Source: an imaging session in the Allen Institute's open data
# Six minutes after an hour of 40 Hz flicker, visual cortex has not gone back to where it started

A mouse ran for an hour under a light that flashed forty times a second. At first the light added almost nothing to the total activity of its primary visual cortex. It changed which neurons were active. The larger surprise came when the light stopped. The neurons it had suppressed mostly stayed suppressed, and a different tenth of the population switched on and was still on when the recording ended six and a half minutes later. At the same moment the cortex lost a habit it had shown since before the flicker: jumping from one group of active cells to another and holding each for many seconds.

This is one exposure in one mouse, whose cortex also changed while the light stayed the same. The cells' behaviour is measured, but the explanations are inferences, and several of them lead back to the eye.

## The circuit and the experiment

Primary visual cortex receives the retina's signals through the thalamus. They arrive mainly in layer 4 and pass up to layers 2 and 3, where excitatory cells fire sparsely under strong local inhibition and also receive signals about movement and arousal. Flicker at 40 Hz is of interest because an hour of it was reported to lower amyloid in the visual cortex of Alzheimer's model mice (Iaccarino and colleagues, 2016), although other work found no such benefit (Yang and Lai, 2023).

The mouse was an eight-month-old female with no disease genes. Her neurons, excitatory and inhibitory alike, made a calcium indicator confined to the cell body. Seven planes from 80 to 310 micrometres deep, covering layers 2 and 3 and perhaps the top of layer 4, were imaged about 9.5 times a second. They held 1,796 cell bodies. The 1,232 with activity distinguishable from noise are the neurons described here. Changes are given as a percentage of a cell's average fluorescence.

The flicker is known from a trace of its light that reached the microscope's detector. It began after ten minutes, ran at 40.0 Hz with equal on and off phases, and ended 60 minutes later. This stray light was removed from the cells' signals. The session's log lists films throughout, but the cortex showed no sign of seeing them: across 20 repeats of one film, the average neuron's repeat-to-repeat correlation was below 0.001, no better than chance. The films were probably hidden from view, although all the repeats fell during the flicker, which could have masked a faint screen. How bright the flicker was, and how dark the enclosure was without it, are unknown.

The mouse was head-fixed on a disc and ran for 98% of the session, at a median of 62 cm/s, covering about 2.7 km. Everything below describes the cortex of a running animal.

## Flicker exchanges active cells and leaves the total almost unchanged

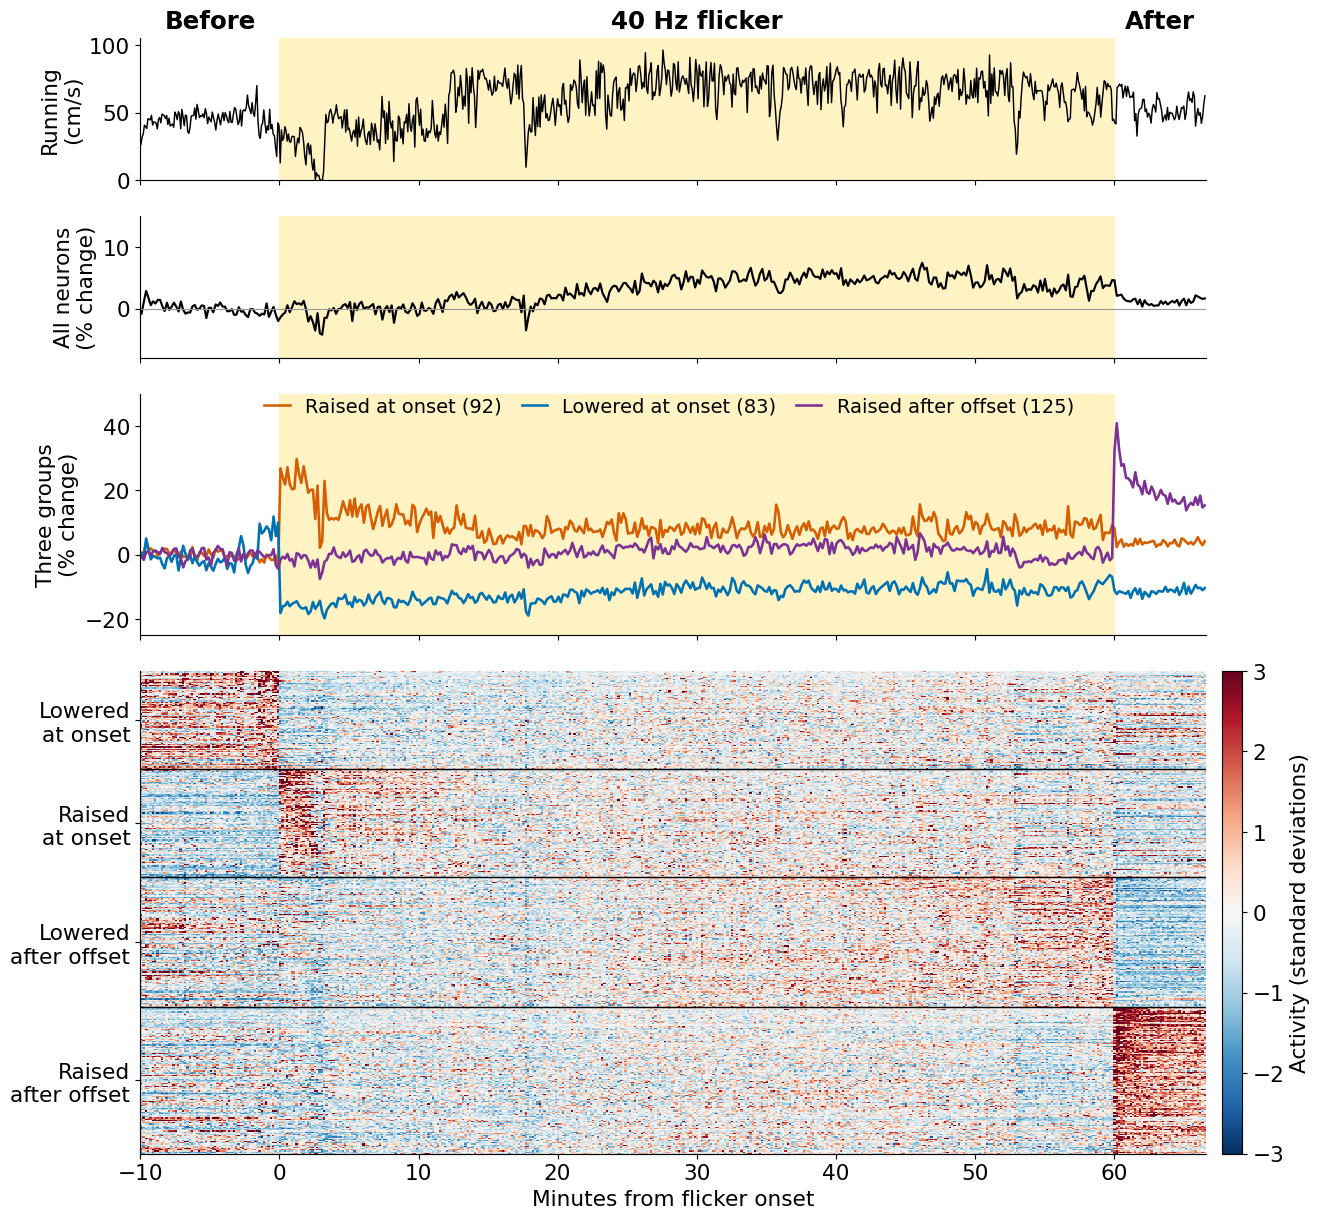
The figure follows the whole session, with the flicker shaded yellow. In the bottom panel each row is a neuron that changed when the light started or stopped.

Between the two minutes before onset and the two minutes after, 92 neurons (7.5%) rose and 83 (6.7%) fell by more than three times their usual variation over such intervals. At a typical moment in the baseline or mid-flicker, fewer than 1% did so in each direction. The median rise was 21% and the median fall 18%. They nearly cancelled, and the population average moved by 0.9%, within its ordinary wandering. The mouse slowed at onset, but the same cells changed by the same amounts at matched running speeds.

Excitation faded more than suppression did. The raised cells stood 24% above baseline in the first two minutes, 13% above in the next three, and about 8% above from the tenth minute on. Some of that early fall is expected of cells picked for a large first response. The lowered cells were 14% below baseline in minutes two to five and still 9% below in minutes 20 to 50.

The population average did climb later, to about 5% above baseline, as the mouse's running speed roughly doubled (correlation 0.76). This was probably an optical change rather than extra firing: cell bodies with no detectable activity brightened by 6%, and the stray light grew in step.

A probable mechanism for the exchange is local inhibition. Cells that gain input recruit interneurons, which lower the activity of other cells and hold the total steady. The suppressed cells may also simply have lost whatever input drove them before the light came on.

**The rhythm itself left no detectable mark on the cells' calcium.** An hour of flicker is enough to reveal a 40 Hz ripple of about 1% in a typical neuron. Only 1 to 2% of neurons showed one, near chance and the same share as among cell bodies with no detectable activity. But the calcium signal fades so slowly that even perfectly timed spikes would ripple their part of it by only 2 or 3%, so moderate locking would have gone unseen. Electrical recordings find that locking to 40 Hz is strong in the thalamus, weak in the upper cortical layers, and found mostly in fast-spiking interneurons (Schneider and colleagues, 2023).

## Stopping the light is as large an event as starting it

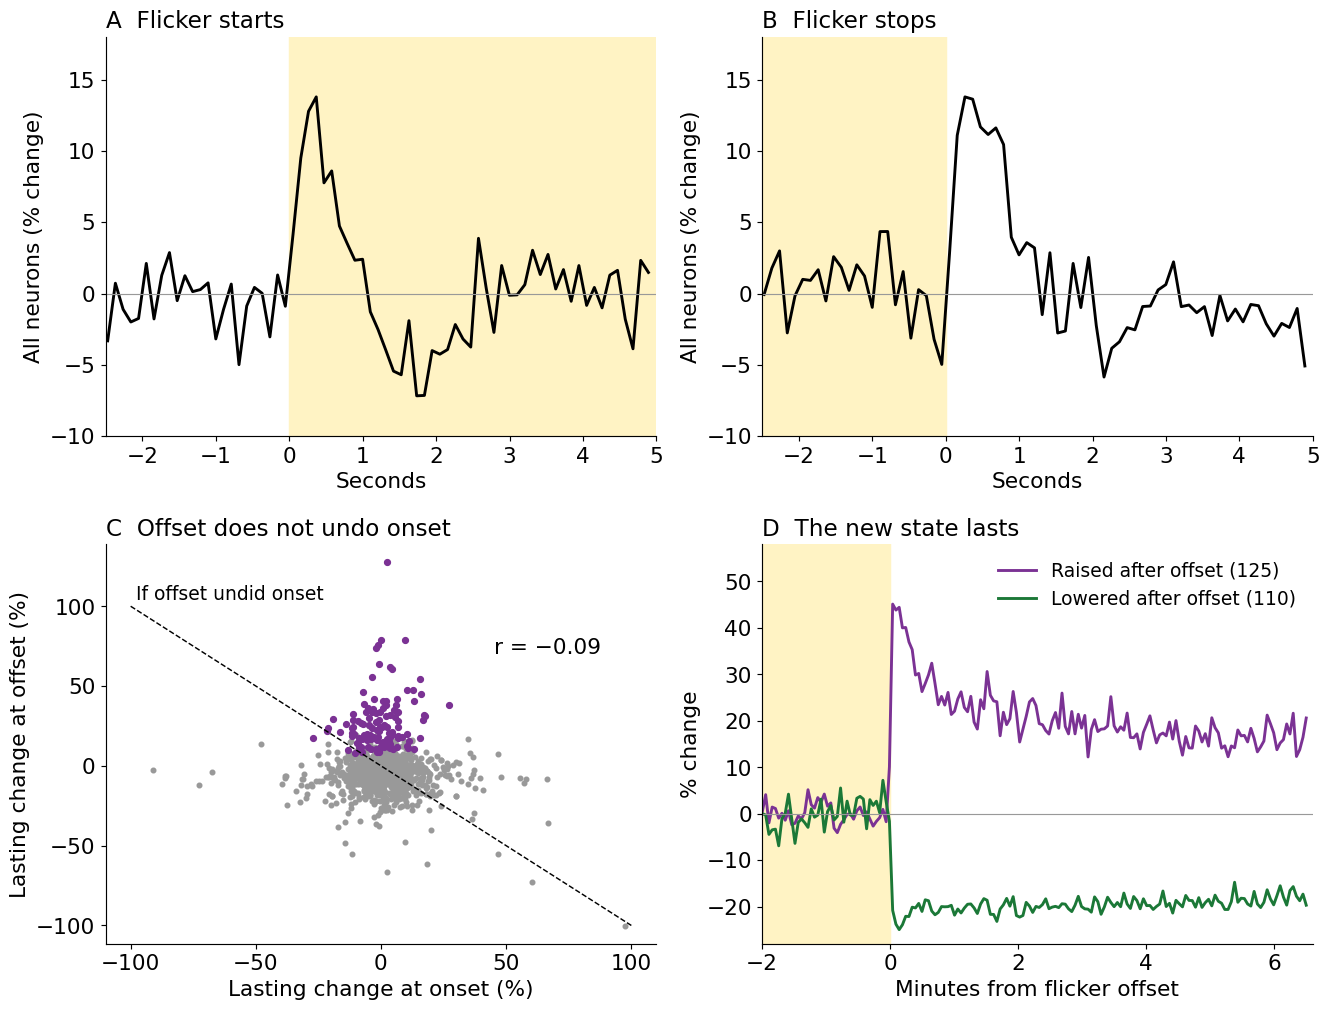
Both edges of the flicker produced a burst (panels A and B). The population rose within 0.2 seconds, peaked at 14% after 0.3 to 0.4 seconds, and was back near baseline after about a second. At onset it then dipped 7% below baseline. The mouse braked at both edges, so she probably noticed them, but ordinary braking moved the population average by only 1 to 3%.

A small minority carried each burst. At onset, 96 neurons (8%) exceeded the level they reached in only 1% of the preceding seconds. At offset, 123 (10%) did. Their median responses were 85% and 80%. Nineteen cells took part in both, twice the chance number but a small part of either group. The onset burst was within the cortex's own range: the largest spontaneous burst in the baseline involved 6% of neurons, and several during the flicker matched the onset.

The bursts at the edges probably reflect the retina's separate pathways for brightening and dimming, which report a change in mean light and then adapt. The dip after onset fits inhibition that outlasts the excitation.

## The cortex then enters a third state

If the flicker were a simple input, removing it would reverse its effects, and the cells in panel C would lie along the dashed line. A handful do. Across the population, a neuron's lasting change at onset said almost nothing about its lasting change at offset (correlation −0.09). Noise does not explain this, because each pattern agreed well with itself across separate stretches of time (0.79 and 0.90).

After offset, 125 neurons (10%) rose and 110 (9%) fell, and the average dropped by 2%. The risers were not the previously suppressed cells rebounding. Only 11 of them had been lowered at onset, against 8 expected by chance. As a group they had stayed near one level through the baseline and the whole hour of flicker. They jumped by 44% in the first ten seconds, lost about half of that with a time constant of 20 to 25 seconds, and then declined very slowly (panel D). In the last minute and a half they were still 16% up, and 89% of them were above their own pre-flicker level. They were found at every depth and did not cluster.

The cells that fell at offset dropped by 23% and were still 18% down at the end. Much of that was a return, since they had crept to 11% above baseline during the flicker. The cells suppressed an hour earlier, at onset, remained 9% below their original baseline.

The new state looks like a change in firing. Fast calcium fluctuations grew in 86% of the raised cells and shrank in 85% of the lowered ones, which a shift of focus would not readily produce. The focal planes drifted less than 4 micrometres over the session, and running speed was nearly the same in the two minutes before and after offset (57 and 59 cm/s).

The cortex also rearranged itself without any change in the light, most strongly near minutes 17 and 53, around times when the mouse nearly stopped. The spread of changes across cells reached 11.6% at minute 53, compared with 12.4% at onset, 14.8% at offset and 5.5% at a typical moment. Such changes lasted and added up: the first and last six minutes of flicker differed 80% as much as the periods before and after it. An hour without flicker might therefore also have left the cortex far from its start. That does not explain why a previously unremarkable group switched on just as the light went out.

A plausible source is the retina. After long exposure to light, photoreceptors recover slowly; in people, rod current takes about 30 minutes to return after a strong bleach (Jiang and Mahroo, 2022). The same dim surroundings would then send the cortex a different signal after the flicker than before it. The persistently active cells might be carrying something like an afterimage. That is a guess, since no measurement of the eye was available.

## Under unchanging flicker, groups of cells take turns

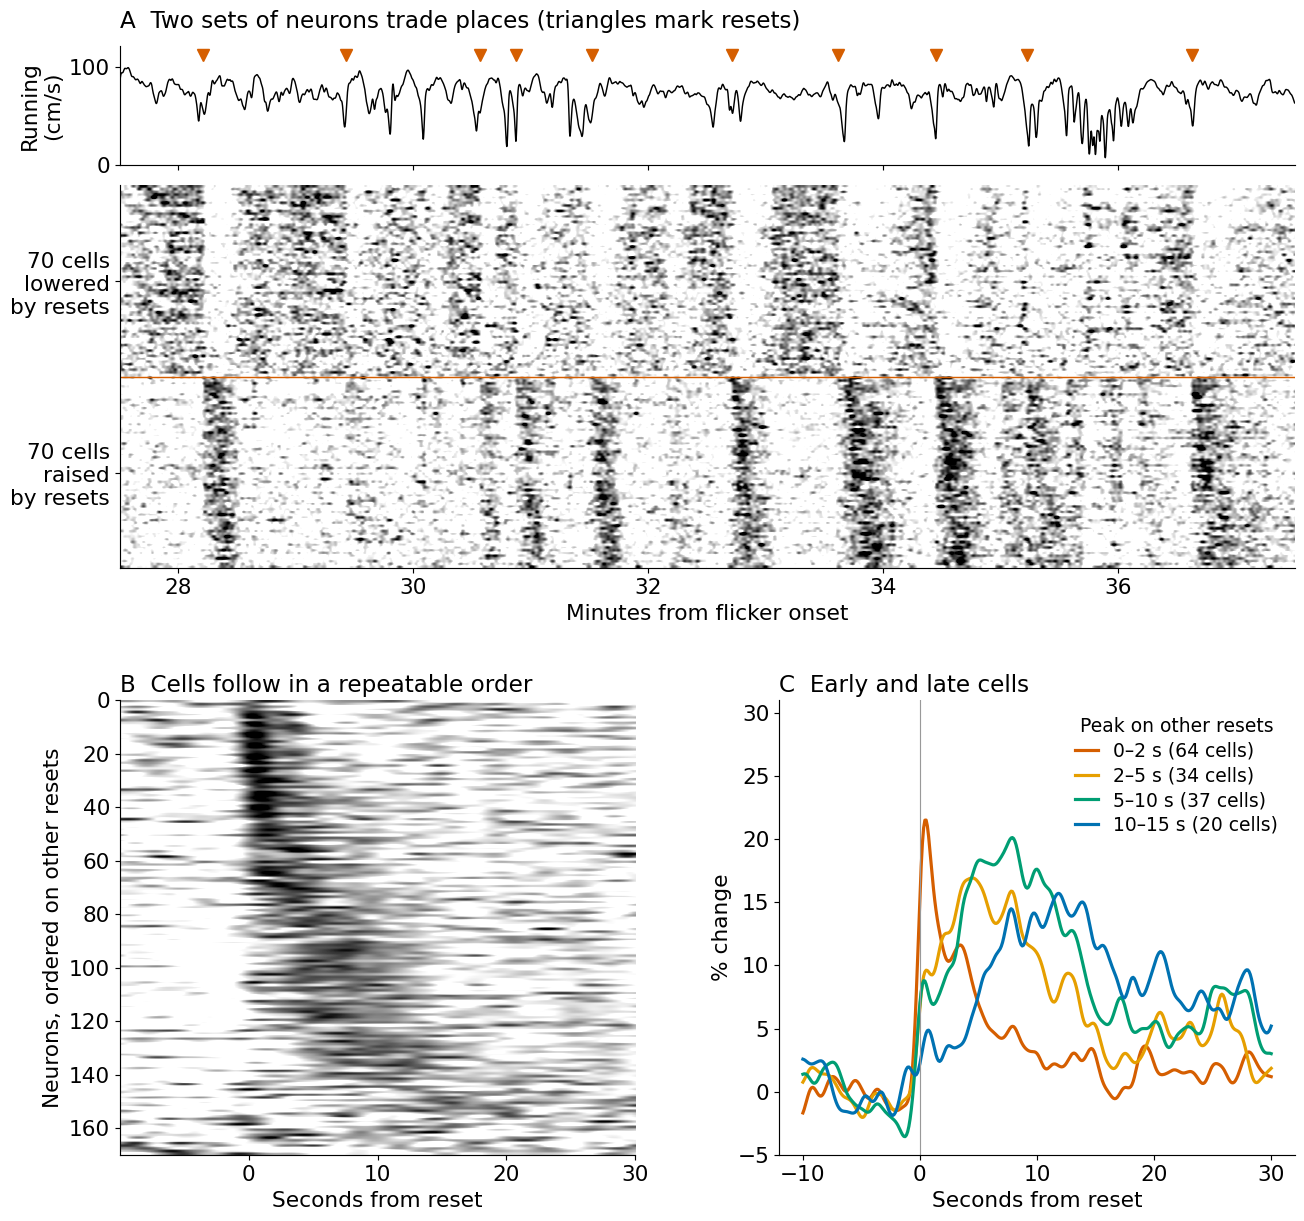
The average pair of neurons was barely correlated during the flicker: 0.009 for cells within 50 micrometres of each other sideways, and 0.005 for cells more than 200 apart. That average hides strong organisation. The population repeatedly jumped to a different set of active cells and stayed there for seconds or longer. The largest jumps were complete in about half a second and occurred across the imaged depths together. There were 17 in the ten baseline minutes and 34 in the hour of flicker, a third of the rate, so the flicker did not create them.

Between minutes 18 and 53, the dominant slow pattern was a seesaw between two intermingled sets of neurons (panel A). One set built up gradually. It was then cut off abruptly as the other came on, an event called a reset here. Counting smaller ones too, there were 32 resets, a median of 55 seconds apart. The return took some 15 to 30 seconds, and the biggest jumps nearly all went in the reset direction (14 against 3). The seesaw held only 5% of the variance in these noisy signals, but two separate sets of planes traced it almost identically (correlation 0.94). The flicker's strength did not change at resets.

On average, a reset started a slow sequence involving about 170 neurons, 14% of the population (panels B and C). Cells grouped by their timing on half of the resets peaked, on the other half, at about 1, 5, 7 and 12 seconds. Individual cells kept their order moderately well (rank correlation 0.55). Beyond about 15 seconds the order was no longer reliable.

Resets tended to come when the mouse checked her stride. Of the 32, 15 fell within 1.5 seconds of a sharp braking, twice the chance rate. But speed recovered within a few seconds while the sequence ran on, and speed and its recent history predicted only 14% of the seesaw's variance.

My best guess is that the eyes were moving. Head-fixed mice make rapid eye movements together with attempted head turns (Zahler and colleagues, 2021), and these movements drive visual cortex through both the retina and a non-visual route from the thalamus (Miura and Scanziani, 2022). A rapid shift of gaze would place a new part of the lit scene on these cells' receptive fields. A slow drift back would then carry the scene across them in a fixed order. A surge of arousal that widens the pupil and slowly subsides could give a similar sawtooth, and so could two cortical groups that inhibit each other and tire.

## After the flicker, the slow switching stops

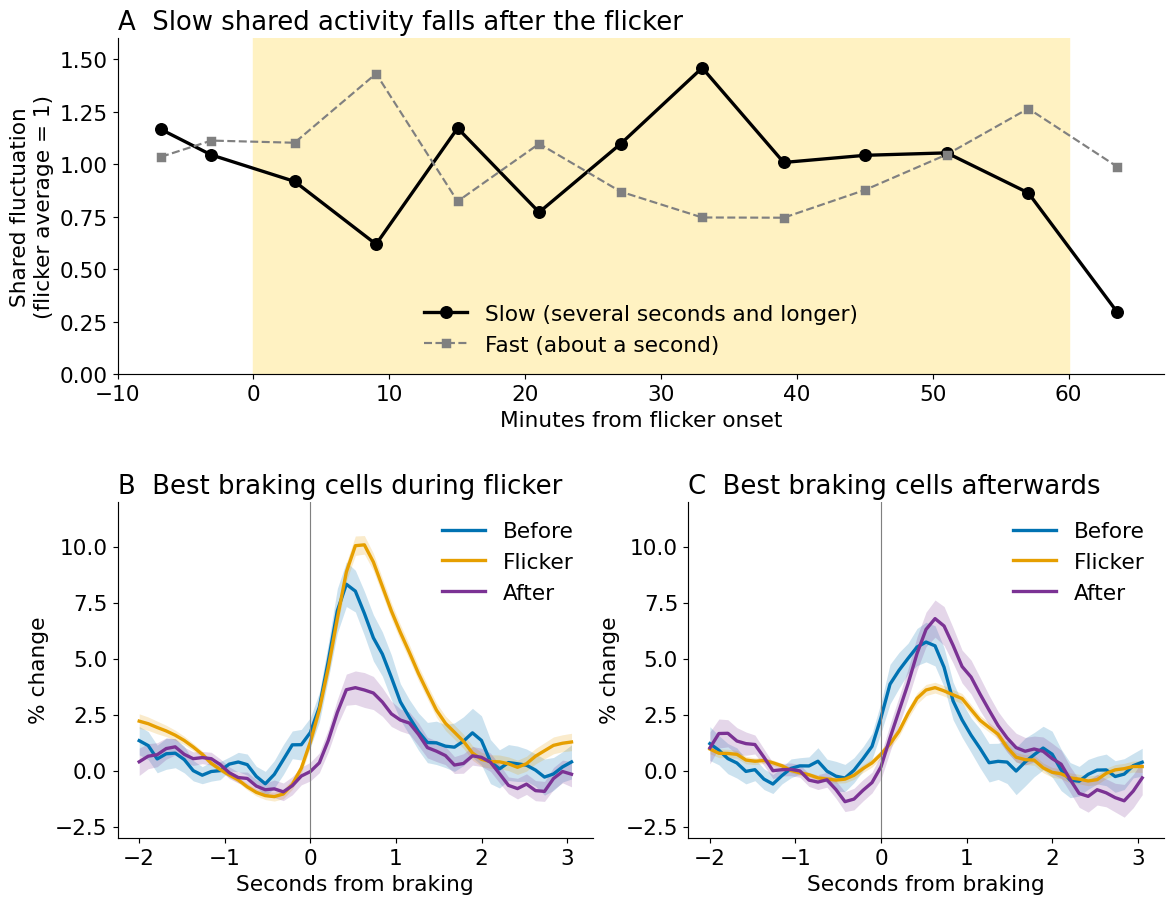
Slow fluctuations shared between neurons in different planes were about as strong before the flicker as during it. Afterwards they fell to 29% of their flicker average (panel A). The lowest of ten equally long stretches of flicker reached 62%. No large jump occurred after the offset, although that alone is weak evidence, since one gap between earlier jumps had been as long.

The loss was selective. Shared fluctuations lasting about a second stayed near their flicker average. The mouse kept running at 54 cm/s and braked about eight times a minute, slightly more often than during the flicker. Movement of the brain is therefore a poor explanation for the earlier switching, because the movement continued and the switching did not.

Which cells fluctuated together also depended on the period. On a scale where 1 means the same pattern of pairwise correlations, allowing for noise, successive ten-minute stretches of flicker scored 0.63 to 0.82, and the first and last scored 0.40. The baseline resembled the flicker at only 0.21 to 0.30, and the period afterwards at 0.17. Baseline activity thus shared the abrupt switches seen under flicker, but few of the partnerships.

This is what one would expect if the slow shared activity came mostly from seeing. Before the flicker, a dark-adapted eye may have made out faint surroundings, or a faint film. Afterwards, a desensitised eye may have seen almost nothing, so that moving it no longer changed the input. If so, much of what looks like spontaneous group activity in the baseline was vision.

## Braking drives a fifth of the neurons, and partly different ones afterwards

During the flicker the mouse braked 384 times, losing at least 20 cm/s within a second. Braking raised activity in 21% of neurons and lowered it in 9%, against about 0.5% each by chance. The response peaked half a second after the sharpest deceleration. The 21% is an upper estimate, because bright objects with little activity also brightened by about 1%, perhaps through tissue movement or blood flow, and over a tenth of them counted as responsive.

The 183 cells that responded best under flicker rose by 6.8% at brakings not used to pick them (panel B above). They had risen 6.1% before the flicker, but rose only 2.1% after it. Weaker braking is not the reason, since the speed lost averaged 24 cm/s before, 38 during and 31 after.

Other cells did the opposite. The 183 best responders after the flicker, only 45 of them in the first group, rose 4.3% before it, 2.7% during it and 4.3% again afterwards (panel C). Across all neurons, counting rises and falls alike, the response afterwards kept about 80% of its size under flicker and two thirds of its baseline size. The part that was lost may have been visual, produced by blinks or eye movements during a change of stride. The rest could be a motor or arousal signal that shows most in whichever cells are near firing.

## What this session does and does not show

In this mouse, an hour of flicker rearranged activity in the upper layers far more than it raised it. It was followed by a state with different active cells, little slow coordination and partly different cells answering the animal's own movements.

Nothing here shows that 40 Hz is special, because there was no comparison with steady light, another frequency or no light. A change within the cortex also remains possible: 40 Hz flicker is reported to raise adenosine, which dampens synaptic transmission, in visual cortex for up to three hours (Zhou and colleagues, 2024). The new state appeared within about a second of the light going out, but losing the light could unmask a slow change in either eye or cortex. An unrecorded change in the background lighting cannot be excluded either. A light-adapted eye is the simplest guess, and it predicts that an hour of equally bright steady light would leave the same state behind.

